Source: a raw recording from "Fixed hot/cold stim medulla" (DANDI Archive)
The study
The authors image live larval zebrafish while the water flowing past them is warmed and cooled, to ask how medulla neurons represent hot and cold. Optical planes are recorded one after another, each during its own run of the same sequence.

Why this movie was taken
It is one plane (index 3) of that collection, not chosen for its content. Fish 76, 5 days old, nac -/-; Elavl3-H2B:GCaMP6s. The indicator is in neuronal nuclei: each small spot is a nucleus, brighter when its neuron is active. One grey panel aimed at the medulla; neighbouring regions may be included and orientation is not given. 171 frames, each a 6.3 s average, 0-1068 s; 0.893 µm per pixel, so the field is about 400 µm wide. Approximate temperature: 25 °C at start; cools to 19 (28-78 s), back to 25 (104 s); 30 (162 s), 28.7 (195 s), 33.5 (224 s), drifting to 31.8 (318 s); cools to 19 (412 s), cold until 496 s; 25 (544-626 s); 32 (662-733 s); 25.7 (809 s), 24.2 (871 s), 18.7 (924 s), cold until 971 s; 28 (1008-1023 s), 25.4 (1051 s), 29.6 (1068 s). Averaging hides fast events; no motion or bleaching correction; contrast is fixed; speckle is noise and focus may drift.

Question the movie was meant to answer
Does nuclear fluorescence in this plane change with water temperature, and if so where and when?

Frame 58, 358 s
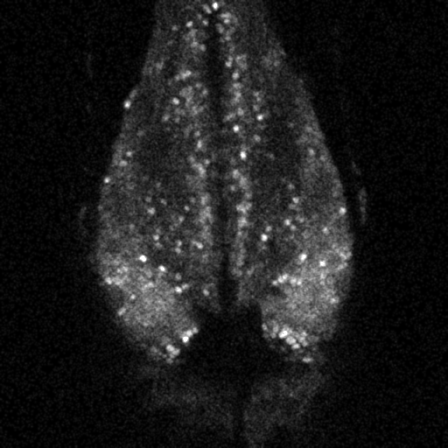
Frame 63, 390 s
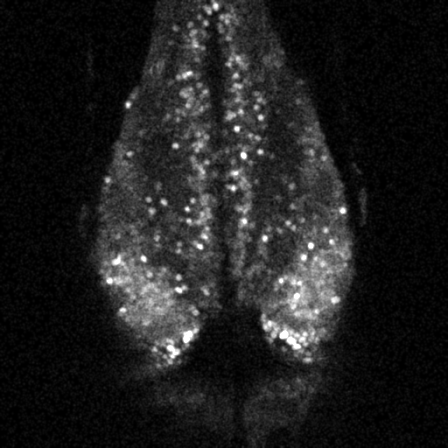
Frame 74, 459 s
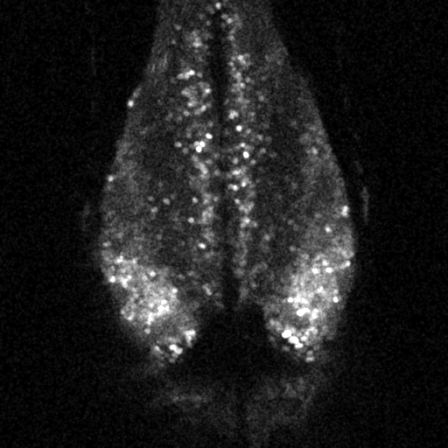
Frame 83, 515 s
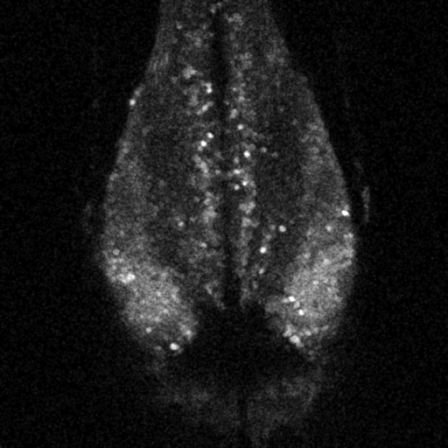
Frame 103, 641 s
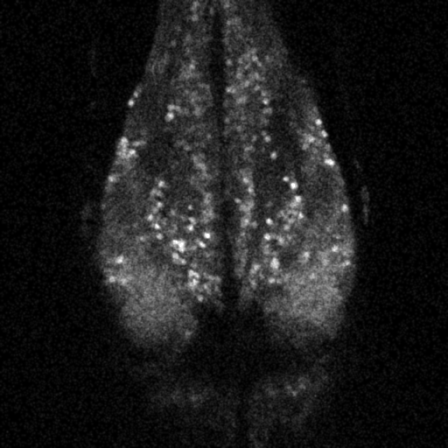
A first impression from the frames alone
The margin clusters answer cooling according to thermal history, and the order of margin and mass reverses between cycles. Seen: in the first cooling from 25 °C the masses are densely lit at 69 s while the margin is almost dark, with only faint nuclei at 88 s. In cooling from warmth the margin is bright by 358 s, while the water is still near 26-27 °C and before the masses. In the stepped third cooling it lights at 773-792 s, is nearly lost at 854-886 s as the masses come on, and returns at 911-942 s. Absolute temperature alone cannot produce this order. Inference: these cells may compare the present temperature with a recent adapted level, or recover slowly from adaptation, while the masses carry a more absolute cold signal. Their identity (cerebellar, valvular or isthmic) is unknown. The plane depth also differs between cycles, so the weak first response could be partly optical.

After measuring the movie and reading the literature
Cerebellar-edge neurons respond to cooling mainly after warmth
In three recordings from two larval zebrafish, 107 of 112 nuclei at the front edge of the cerebellum brightened more when water cooled after a warm spell than when it cooled from 25 °C, although why (comparison with recent warmth, or an after-effect of heat) is not settled.

Not run, and needed: equal cooling ramps from different warm levels in shuffled order, with volumes. Without it the cause stays open, and the available model test split by fish.

Water around larval zebrafish was cooled from 25 °C, then from 32 °C after a warm spell, then in two steps. Seen: nuclei at the midbrain-facing cerebellar edge barely answer the first cooling while the mass behind lights up; in the second, the edge lights first and strongly; in the stepped cooling of the main movie it lights, fades near 24-25 °C and returns. With nuclei chosen without looking at the second cooling, 107 of 112 margin nuclei in three movies of two fish respond more to the second cooling than to the first, against 58 of 164 mass nuclei. The first reader's observation holds. Its order reversal is narrower: margin-first in the second cooling is 3 of 3 movies, mass-first in the first cooling 2 of 3 (a tie in plane 2), and mass-first in the last cooling is significant in 2 of 3, weakly so in the main movie.

Absolute temperature alone is a poor account. Near 25-29 °C, 111 of 112 margin nuclei are brighter while falling from warmth than on hold at 25 °C, and a flexible temperature curve predicts held-out cooling badly. Rate alone also does poorly, though in plane 2 the slower step from 32 °C beats the first cooling in only 9 of 23 nuclei.

Why history matters is not shown. A drop below a short running mean of temperature predicts best in both fish 76 movies (held-out R2 0.83, 0.55). In fish 90, accumulated heat combined with cooling does better (0.74 against 0.57), and the margin rises at 244-257 s, barely below the hottest water, and again on the 32 °C plateau before cooling starts. In fish 76, planes 5 and 6 show a brain-wide surge at 327-339 s, the seconds at which the margin lights in planes 2 and 3. An after-effect of heat is therefore a serious rival, although none of the three margin movies shows such a surge. At matched cold temperatures the final cooling exceeds the first only modestly.

A change of depth between the first and second coolings is not excluded (structure correlations 0.63-0.78), but in plane 2 the final cooling matches the first at 0.94 and 19 of 23 nuclei are still brighter. Averaging and clipping would blur or shrink the effect.

The record does not mention it and no source paper was found. The nearest paper read is a hindbrain calcium surge on deep gradual cooling (PMC8996001), without a margin population or thermal-history comparison. Cell identity is unknown.

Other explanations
1. After-effect of heat / raised excitability (about 35%). For: best model in fish 90 (0.74 vs 0.57); fish 90 margin rises during warmth before cooling; strongest response follows the hottest spell (33.5 °C); in fish 76 planes 5 and 6, 2 of 2 movies show a brain-wide surge at 327-339 s, rise 3.2-3.4 times the field median, the same seconds as margin onset in planes 2-3 (333-342 s). Against: 0 of the 3 margin movies show a brain-wide surge; adaptation fits better in both fish 76 movies; the margin recovers and responds again to cold in the last cooling.

2. Optical depth (about 5-10% as main cause). Structure correlation of cycle 1 with cycle 2 is only 0.72 (main), 0.78 (plane 2), 0.63 (fish 90), and activity contributes to it, so a plane change between those cycles is not excluded. Against: in plane 2 the final cooling matches cycle 1 at 0.94 yet 19/23 nuclei are brighter; repeats in another plane and fish.

3. Absolute cold: rejected; the response starts near 30 °C in cycle 2 and is absent on hold at 25 °C.

4. Cooling rate alone: rejected in 2 of 3 movies (slower step from 32 °C beats faster cooling from 25 °C); in plane 2 the step does not beat it.

5. Thermal change of indicator brightness: cannot give the margin/mass difference at equal temperature.

6. Motor or arousal drive, fixed stimulus order: not testable.

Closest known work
PMC8996001 (opened), nearest paper read: gradual cooling of zebrafish larvae to about 11 °C gives a calcium surge in hindbrain and pretectum, earlier in hindbrain, gone after rewarming. Same: calcium rises on cooling in a field reaching the cerebellum. What is left as new: a localised margin population, response at 25-30 °C, dependence on prior warmth, order against the mass. It cites a spreading depolarisation on noxious heating (Andreassen et al., preprint, not opened), relevant to rival 1.
PMC13121368 (opened): only cites preoptic involvement in temperature navigation.
PMC11255392 (not opened; abstract): granule-cell responses to visual flashes, no temperature.
PMC10445687 (not opened; abstract): spreading depolarisation after hyperthermic seizure in mutant mice.
Two guessed ids for earlier larval heat-processing papers were not in the collection, so adapting heat ON/OFF cells described there remain an untested lead from memory.

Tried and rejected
Static temperature, pure rate, warm-gated rate and static-plus-rate models. Heat-dose models: not rejected. Depth matching of main to planes 2 and 5 was uninformative (0.28-0.45; 0.09-0.15) and the rim-position measure failed on midbrain signal. Margin nuclei could not be separated in planes 5-6. My first nucleus selection used temporal SD and favoured second-cooling responders; the selection excluding that cooling gave the same main effect.

Processing check: each frame averages 15 raw frames and is smoothed, and the nuclear indicator is slow, so onsets are good to about 6-10 s and sharp events are hidden; this cannot create differences between cycles processed alike. Fixed contrast clips the brightest nuclei, which would shrink, not create, the second response. A single plane with drift is the one excerpting risk (rival 2).

